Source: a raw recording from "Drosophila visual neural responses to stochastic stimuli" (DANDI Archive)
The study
The authors manipulate ion channel expression in single neuron types of the fruit fly motion-detection circuit and ask how the timing of their signals sets the speed tuning of motion detection. Mi4 neurons are inhibitory medulla inputs to the direction-selective T4 cells.

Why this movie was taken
It is one of many recordings of Mi4 calcium signals, from control flies and from flies with RNAi against the calcium channel cacophony in Mi4. This is an RNAi fly (Mi4_GC6f_cacRNAi, female), alive, with the optic lobe imaged by two-photon microscopy (930 nm). Mi4 expresses GCaMP6f, brighter as calcium rises. One greyscale panel. The clip is the first 780 of 11577 raw frames, 4 averaged per frame: 195 frames over 0 to 59.69 s, about 0.31 s apart, assuming the stated 13 Hz (the series header says 3 Hz, taken as an error). Visual stimuli were used, but which ones and when is not stored; stripes or uniform flicker are probably stray stimulus light. Stored frames appear motion-corrected, so black margins and jumps can occur; 23 raw frames were shifted back. No bleaching correction. Fixed contrast, set for this movie alone, so brightness cannot be compared between files. Slight smoothing, enlarged 2x; scale and orientation unknown. The clip was not chosen for its content and may be uneventful.

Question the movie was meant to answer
Does Mi4 fluorescence change over time in this RNAi fly during the session, and if so where, when and how uniformly?

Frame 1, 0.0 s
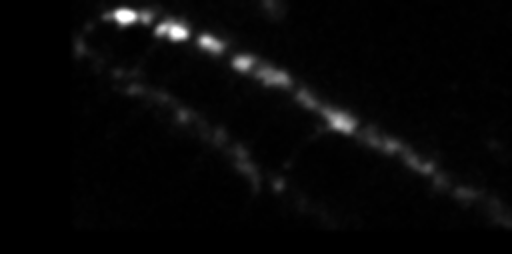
Mi4 neurons repeat once per column across the fly's medulla, each sending a neurite through the layers with arbors at outer and inner levels. Other work shows that Mi4 is GABAergic, depolarizes to brightening with slow, sustained signals, and inhibits T4 dendrites in layer M10. That delayed inhibition on one side of the T4 receptive field helps make T4 direction-selective. Cacophony is the pore-forming subunit of the fly's Cav2-type voltage-gated calcium channel, so knocking it down should weaken or reshape how voltage becomes calcium entry and GABA release. GCaMP6f reports what calcium signal remains.

Here the Mi4 arbors form two roughly parallel bands, with a thin process partly bridging the dark neuropil between them. The stronger band breaks into spaced clumps, probably the arbors of neighbouring columns; it may be the M10 terminals and the fainter band the outer arbors, but the layers cannot be assigned without orientation. Signal is strongest in the clumps at one end of the main band and falls along it. That gradient could reflect resting calcium, uneven GCaMP6f expression or a tilted focal plane, and one frame cannot show whether any cell is responding. This frame is therefore the baseline for comparison.

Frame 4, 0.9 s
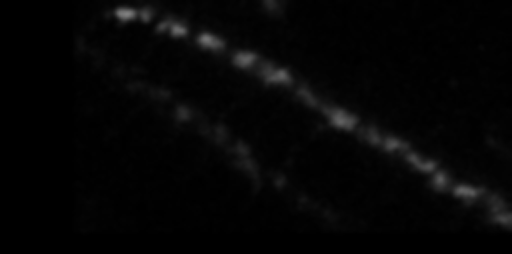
Calcium is probably falling in the Mi4 neurons whose arbors were strongest at the start. The two end clumps of the main band lose well over half of their signal in under a second, dropping progressively from frame to frame, while most arbors further along, through mid-band, lose about a third to a half. The fainter band dims too, as expected if whole columnar cells were relaxing together and pumps and exchangers were clearing calcium from both arbor levels. A decline over several tenths of a second is also plausible for GCaMP6f unbinding calcium.

The far end of the main band does the opposite: its three outermost clumps roughly double or more, though from a low level. Neighbouring columns could be receiving different input, but a small tilt or depth shift of the brain could also dim one end and brighten the other, and the bands do move slightly. Without stimulus timing, this is not yet a visual response. Because the initial gradient flattens so quickly, fixed differences in GCaMP6f expression cannot explain all of it.

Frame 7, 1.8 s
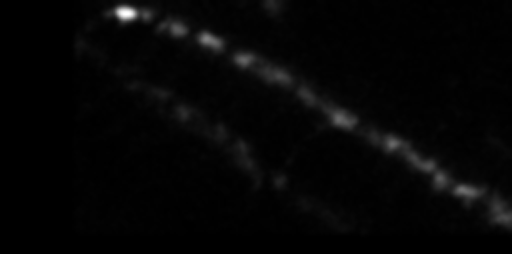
Calcium is probably rising sharply in one Mi4 column. The arbor at the extreme end of the main band dims slightly until 1.2 s, then climbs over the next two frames to become by far the strongest. The arbor two clumps along rises modestly by 1.5 s and then levels off, while the clump between them stays dim and most of the band changes little. A tilt or focus shift should affect neighbours together, so this selectivity favours column-specific activity and makes the earlier fall at this end more likely to be real calcium decay.

A local depolarization, perhaps from brightening in that column's visual field, could open calcium channels here, but the missing stimulus timing leaves spontaneous activity possible. If this is calcium entry, cacophony RNAi has not abolished it; residual Cacophony or other calcium channels could carry it. A faint neurite curving from this arbor toward the weaker band may be the same cell's, but that band shows no comparable rise.

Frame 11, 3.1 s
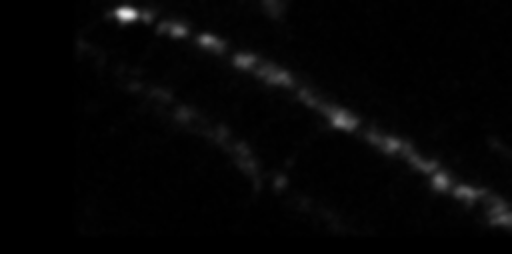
Calcium probably stays high in the end Mi4 column. Its arbor dims somewhat by 2.8 s and partly recovers by 3.1 s, but remains far stronger than its neighbours for more than a second after its jump. The arbors at this end lost much of their signal in under a second at the start, so slow GCaMP6f unbinding alone is unlikely to explain the plateau. Continued calcium entry, perhaps from sustained depolarization, would fit the slow Mi4 signals known from other work, although slower clearance or a lasting small focus shift could also hold the signal up.

The arbor two clumps along fades slowly, so its earlier modest rise was not maintained. Toward the far end, one compact arbor strengthens slightly while the next one weakens, but these differences are close to frame-to-frame flicker. The fainter band stays nearly steady, so there is no sign of a response shared across columns.

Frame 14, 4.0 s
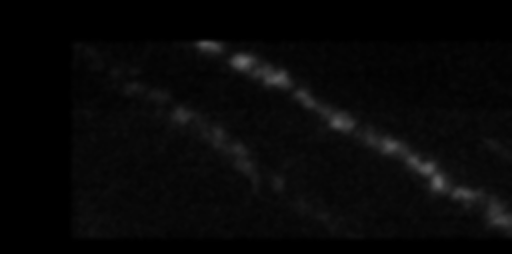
Calcium in the end Mi4 column is probably beginning to fall: its arbor dims frame by frame from 3.1 to 3.7 s while remaining the strongest. Reduced calcium entry with continuing clearance would fit, but other arbors also soften by 3.7 s, so movement or a focus change may contribute. The plateau may therefore be ending, but its decay cannot be followed, because by 4.0 s this arbor and its nearest neighbours lie beyond the cropped margin and their calcium is unknown.

The crop probably reflects a sudden brain movement, since the remaining arbors stay registered. A muscle contraction or the fly struggling could cause it. The spacing of these arbors is preserved, arguing against a large depth change. The mid-band arbor that was strongest at 3.1 s dims modestly, which could be calcium decline or motion.

A faint haze at 4.0 s also covers neuropil without Mi4 arbors, so it is probably stray light rather than calcium. If it marks stimulus onset, the visible Mi4 cells show no clear shared response yet.

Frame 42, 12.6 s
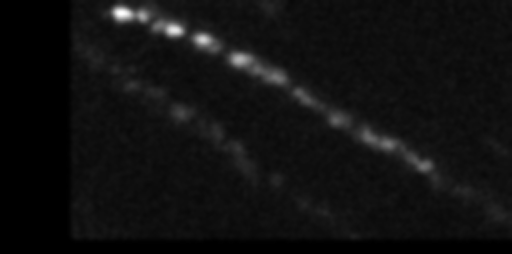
Mi4 columns respond to light: calcium rises together across most arbors in each of two haze periods, each about 2 s long, from about 4.2 to 6.2 s and 8.3 to 10.4 s. In the first, the leading-end arbors are strong within half a second while mid-band arbors keep climbing until light-off, as expected for sustained Mi4 drive. The fainter band follows. Each time the arbors outlast the haze by a few tenths of a second and are near their low about 0.6 to 1 s after light-off, which fits calcium clearance and GCaMP6f unbinding, not added stimulus light. Haze and calcium return together by 12.6 s. The brain also jumps at the first two light onsets, perhaps a startle, but the signals stay high after it settles.

Columns differ: one near the leading end holds its signal through the first period but sags by 9.2 s in the second, while its neighbour toward mid-band climbs until 10.2 s. The outermost far-end arbors do the reverse, weak in light and stronger in darkness, perhaps from surround inhibition. That repeated opposition makes a chance focus shift a weaker explanation for their earlier brightening. Cacophony knockdown therefore leaves substantial calcium signals in Mi4, though a control is needed to judge their size and speed.

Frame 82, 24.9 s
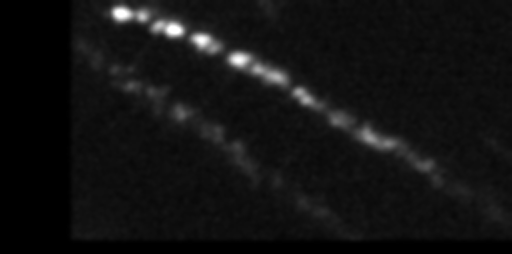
Mi4 columns repeat the light-locked calcium cycle through three more haze periods, about 12.4 to 14.5 s, 16.4 to 18.5 s and 20.5 to 22.6 s, and enter a fourth at 24.6 s. That regularity, about 2 s on and 2 s off, strengthens the case for ON responses. From the formerly strongest end through mid-band, arbors stay bright or climb while the haze is present, are still strong as it fades, and are dim within a second. The fainter band follows, as expected if calcium changes at both arbor levels of the same cells.

Column differences recur too. An arbor near the end sags in light while its neighbour toward mid-band climbs, then stays among the strongest in darkness and rises again at light onset. Its response is more transient in these three periods, perhaps because local or surround inhibition differs. The outermost far-end arbors again strengthen in darkness and dim in light, which added stray light cannot explain.

Peaks hold or grow from the first to the third of these periods in most responding arbors, by about a fifth at mid-band, so there is no sign of rundown. Movement at 16.6 to 17.5 s blurs the arbors and makes the start of the second period less certain.

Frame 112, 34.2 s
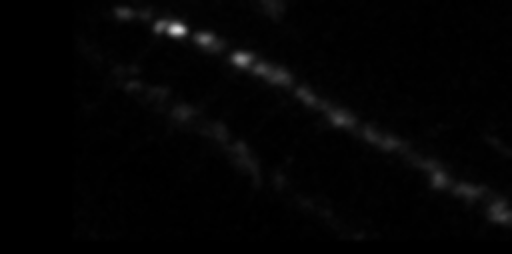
Mi4 columns give their strongest light-locked response of the series, then a smaller one, and most rest at low calcium in darkness. During the haze from 24.6 to 26.7 s the mid-band arbors climb well above the preceding periods and the weaker band reaches up to about twice its usual peak. With haze from 28.7 to 30.8 s most mid-band peaks drop back by about a quarter to two fifths, close to the earlier range. A focus shift could add to the large response, but the smaller one could also reflect adaptation, so steady output cannot be read from this pair.

After the haze vanishes at 30.8 s, arbors drop steeply by 31.1 s and bottom out near 31.7 to 32.0 s, and the weaker band follows. Some mid-band arbors then creep up slightly through 34.2 s without haze, perhaps recovering from an OFF hyperpolarization.

The column near the end that had sagged in earlier light stays high through both periods. Its arbor strengthens slightly by 31.1 s as its neighbours fall, then sags and partly recovers by 34.2 s, so its response shape is not fixed. Far-end arbors also gain signal in darkness. Release from surround inhibition could explain both, but cell-specific resting calcium or spontaneous activity may contribute.

The fall at the movie's start now looks like this same OFF decay.

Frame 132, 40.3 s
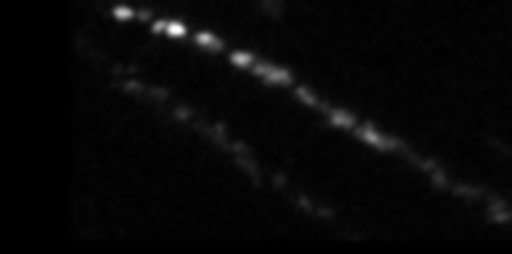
Most Mi4 columns stay at low calcium until a new ON-like response begins, and the column at the extreme end leads it. Its arbor is dim through 39.1 s, then jumps by 39.4 s and is stronger still at 40.3 s. Calcium in the other arbors through mid-band rises clearly only by 40.3 s. A faint haze builds smoothly from about 38.2 s to roughly a sixth of the earlier light level at 40.3 s, so a weaker, gradual stimulus is probably present. This end column also rose alone near 1.8 s, before haze appeared at 4.0 s, so its receptive field probably meets a local brightening first, making purely spontaneous activity less likely.

The column next to it, variable before, stays high from 34.8 to 36.3 s and falls to a low by 37.8 s without haze, then climbs to 39.4 s and dips again as the haze builds, so local input or intrinsic activity is shaping it too.

By 40.3 s, mid-band arbors and several fainter-band arbors brighten, as expected if columnar cells fill both levels with calcium, while far-end arbors dim again. The slow rise noted at 34.2 s lasted only to about 36.3 s in one mid-band column and stopped earlier in others, weakening the idea of steady recovery from hyperpolarization.

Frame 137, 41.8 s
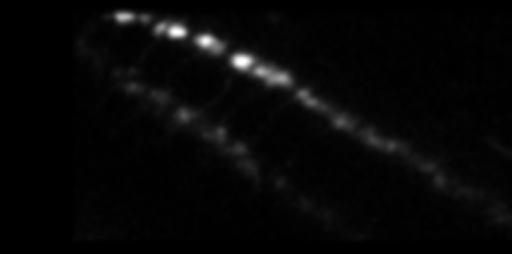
Mi4 calcium completes the ON-like rise across most columns and then begins to fall, so this response is briefer than the earlier light-locked ones. Columns next to the leading end column gain most of their signal by 40.6 s, and the more distant ones by 40.9 s. Most peak near 40.9 to 41.2 s. Signal then falls in roughly the reverse order: the distant arbors lose most of their gain by 41.8 s, whereas columns nearer the leading end stay strong, possibly through longer-lasting input. The end column itself is already falling at 41.8 s.

The weaker band rises and falls too. A thin neurite now links a persistently strong arbor to a weaker-band arbor, supporting the idea that both belong to one columnar cell.

The outermost far-end arbors dim again as the others climb, while their neighbours toward mid-band rise briefly at 41.2 s, so opposition is confined to the extreme columns.

The faint haze that had peaked at 40.3 s is almost gone at 40.9 to 41.5 s, just when calcium is highest. Scattered Mi4 fluorescence would rise and fall with calcium, so the haze is more likely weak stimulus light. A brightening or moving pattern crossing the receptive fields would fit, although its form is unknown.

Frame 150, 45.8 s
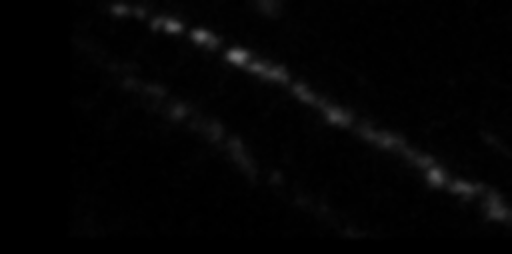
Calcium drains from most Mi4 columns and settles at the low level seen in earlier dark periods. The fall is fast at first: arbors from the leading end through mid-band lose much of their signal by 42.5 s, and most are near their low by 43.7 s, then change little. That shape fits calcium entry stopping while clearance and GCaMP6f unbinding finish. A second faint haze appears meanwhile, strongest near 42.8 s and gone by about 44.5 s, so weak stimulus light probably returns while most columns are already emptying.

One column between the leading end and mid-band breaks the pattern. Its arbor dims by 42.2 s, rebounds to a peak at 42.8 s while arbors toward the leading end keep falling, then drops by 43.4 s. Its connecting neurite and the weaker-band arbor it reaches brighten at the same moment, further support for one cell spanning both levels. A brief local depolarization, perhaps driven by the weak stimulus, is likely, although slight brain movement may contribute.

Far-end arbors strengthen from about 43.1 s and largely hold that gain, repeating their opposition to the other columns, probably as surround inhibition lifts.

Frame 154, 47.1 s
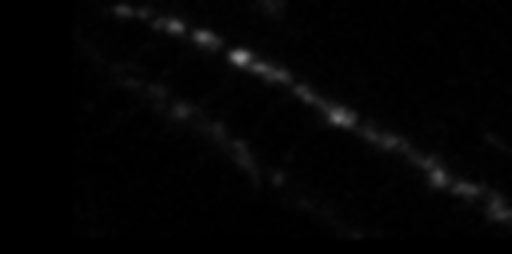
Most Mi4 columns rest at low calcium with no haze, so the network seems to be waiting in darkness between ON-like responses. Arbors toward the leading end vary only within flicker, and the column there with transient responses shows no lasting rise. Clearance has therefore probably already balanced the residual calcium entry.

One mid-band column is a modest exception: its arbor gains signal by 46.2 s and holds the gain through 47.1 s while its immediate neighbours barely change. A weaker-band arbor on the same side also looks slightly stronger by 47.1 s, though too faintly to assign it to the same cell. A small local depolarization or spontaneous calcium entry would fit this selectivity, but a slight brain shift could contribute.

Far-end arbors largely keep the signal they gained after the last response, with the one nearest mid-band still the strongest. Holding that level for over a second more fits a sustained dark state, perhaps with surround inhibition lifted, better than a brief rebound.

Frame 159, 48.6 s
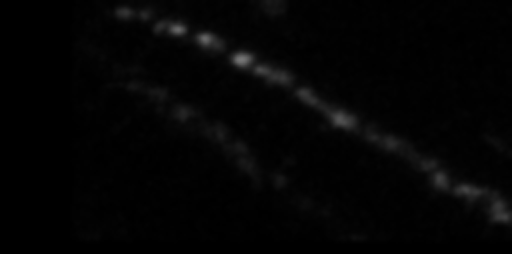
Most Mi4 columns stay at low calcium, and the one small mid-band rise eases but does not end. The mid-band arbor that had gained signal by 46.2 s dims by 47.4 s and a little more by 47.7 s, then holds at about one and a half times its level before the rise. The weaker-band arbor on the same side also stays slightly raised, and a faint neurite seen in earlier responses connects these two, so one cell filling both levels is likely. The neighbours of the main-band arbor barely change, which favours a column-specific step in calcium over a brain shift. Calcium entry in this cell has probably settled at a slightly higher rate, from weak steady input or intrinsic activity, rather than stopping.

Far-end arbors keep their raised signal, with changes close to flicker. Their dark-state calcium has now lasted about five seconds, so it looks like a maintained level, perhaps from steady input without surround inhibition. No haze appears and the rest of the weaker band holds steady, so no new ON-like response has begun.

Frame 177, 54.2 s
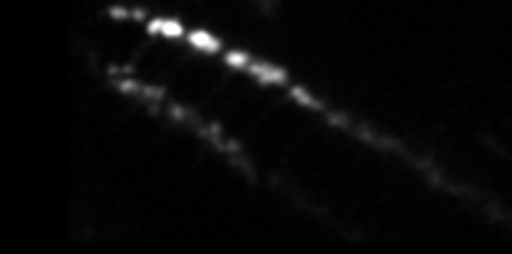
The Mi4 columns leave their dark-state low and build a new ON-like calcium response in two phases. Calcium stays near baseline through 51.7 s, then rises gradually from 52.3 to 53.5 s in columns from the leading end to mid-band. The end column is among the first to rise, as before, but it has slipped back by 54.2 s, just as the columns next to it jump to the strongest signals of this interval. A faint haze accompanies the slow phase, building from about 51.7 s to a peak at 52.9 s and easing by 53.5 s, again roughly a tenth of the earlier light level. The column order would therefore fit a weak brightening reaching neighbouring receptive fields at different times, though its form is unknown.

The weaker band barely follows the slow phase, then brightens sharply with the jump, and thin neurites appear between the bands. This fits strong depolarization driving calcium into both arbor levels, with small rises perhaps lost in the weaker band's low signal. Far-end arbors dim progressively, again consistent with surround inhibition. A focus shift may sharpen some arbors, but it poorly explains the gradual build-up. Calcium signalling therefore remains robust late in this RNAi clip.

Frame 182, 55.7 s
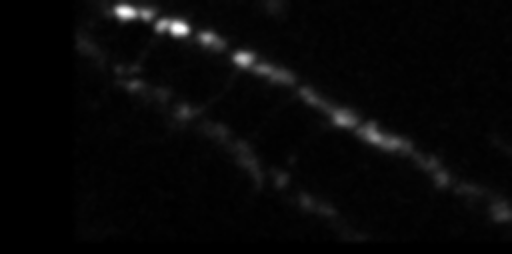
The ON-like calcium response now spreads along the Mi4 array into the inner part of the far end. Columns near the leading end passed half their rise by about 53.2 s, and those beyond mid-band do so only at 54.5 to 54.8 s. The inner far-end columns are strong at 54.8 to 55.1 s, as are weaker-band arbors toward that end. The outermost far-end arbors do not join: they are at their dimmest when the response is strongest, and the last one recovers only from about 55.1 s. The boundary between excited and suppressed columns therefore moved outward by about one column, so the balance of local drive and surround inhibition probably depends on the stimulus pattern.

Peaks are staggered too: a column near the leading end is already falling at 54.5 s, while mid-band columns hold until about 55.1 s, then fall steeply by 55.7 s. A brightening crossing successive receptive fields would fit, and a second faint haze peaks at 55.1 to 55.4 s. A tilt may contribute, but explains staggered peaks poorly. Thin neurites linking the bands sharpen meanwhile, supporting shared columnar cells.

The end column, partly cropped around 55.1 s, is stronger at 55.7 s than before the crop, so its calcium has probably risen anew while most columns clear theirs.

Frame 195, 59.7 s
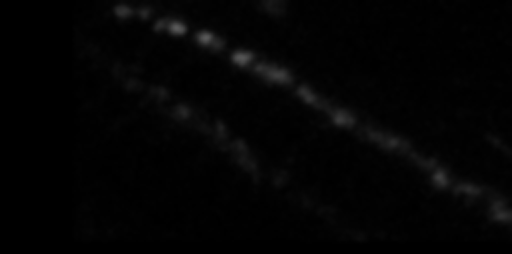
Calcium drains from the Mi4 columns, and the array returns to its low resting state. Most mid-band arbors finish the steep part of their fall by 56.3 s, and the thin neurites linking the bands fade with them, as expected if calcium entry stops throughout each cell while clearance and GCaMP6f unbinding continue. The end column, which rose late, also empties late: its arbor is still strong at 56.3 s and reaches its low only around 57.5 s. Its delayed input probably just ended later. The faint haze fades over about the same time and is gone by about 57.5 s.

Far-end columns split. Those nearer mid-band fall with the rest. One compact arbor further out, weak in most light periods, instead climbs to its highest signal since the start of the clip near 57.2 s, then loses about half of it by 59.7 s, so this looks like a transient rebound, perhaps as surround inhibition lifts. The outermost arbor stays near its dark level. Elsewhere, changes after 57.8 s are close to flicker.

Over this clip, Mi4 in this RNAi fly therefore shows repeated, reversible calcium responses that differ among columns, without obvious rundown. Whether cacophony knockdown shrinks or slows them needs controls and stimulus timing.

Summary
Mi4 neurons repeat once per medulla column, and GCaMP6f reports calcium in their arbors at two levels. In other work they depolarize to brightening and inhibit T4. Here, calcium fell in most columns in the first second, then rose in the end column near 1.8 s. From about 4.2 to 30.8 s, stray-light haze came in seven pulses, about 2 s on and 2 s off. In each, calcium rose from the leading end to mid-band during the haze and outlasted it by a few tenths of a second, as expected for ON responses followed by clearance. The outermost far-end columns dimmed in light. The sixth response was the strongest of the seven at mid-band.

After 31 s most columns stayed low except for two responses, near 40 to 42 s and 52 to 56 s. Each came with a faint haze, at most about a sixth of the pulse level, that rose gradually, dipped and rose again. Columns rose and fell at different times, spreading from the leading end over about 1.5 s in the second response, so local or moving stimuli are likely. By 59.7 s the array was low again, with no obvious rundown.

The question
Yes: Mi4 fluorescence changes repeatedly and reversibly in this RNAi fly. The movie answers when and where clearly, but the cause only partly. Main-band arbors from the leading end to mid-band change most, and the weaker band follows. They are bright in all seven haze pulses and again near 40.3 to 41.5 s and 53.2 to 55.4 s; they are low at 47.1 and 59.7 s. Changes are not uniform: the outermost far-end columns usually oppose the others, one near-end column sags in some pulses and holds in others, and onset and peak times differ. Haze cannot explain signal that outlasts it or dims within it. Motion limits some columns, as at 4.0 s, and display clipping hides the true peaks of the brightest arbors. The two control clips examined show no matching pulse series and have their own contrast scaling, so the effect of cacophony knockdown remains unknown.

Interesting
1. The outermost far-end columns lose calcium in every pulse and both later responses, while their inner neighbours join at 54.8 to 55.1 s. Surround inhibition could outweigh local drive, especially if the outer receptive fields lie off the screen. One possible source is the wide-field GABAergic C2 neuron, which contacts L5, the main input to Mi4 [PMC13211874]. I am fairly sure of the pattern but unsure of the cause. Mapping receptive fields with small and large spots, with and without GABA receptor blockers, would test it.

2. Several mid-band columns held less calcium between the pulses than before 4 s, and some of these also than late in the clip; others returned to the same low level after 31 s. Light-off may push some Mi4 cells below rest, and the later low state, called darkness in some notes, may be a different background. I am moderately sure of the difference, less of its cause. Voltage imaging with known luminance steps would test it.

3. One mid-band column stepped up at 46.2 s without haze and stayed about one and a half times its former level until the last response began. A weaker-band arbor linked to it rose as well. Sustained calcium entry through residual Cacophony or other channels is possible. I have moderate confidence in the step and low confidence in the cause. Long recordings in darkness from control and RNAi flies, with channel blockers, would test it.

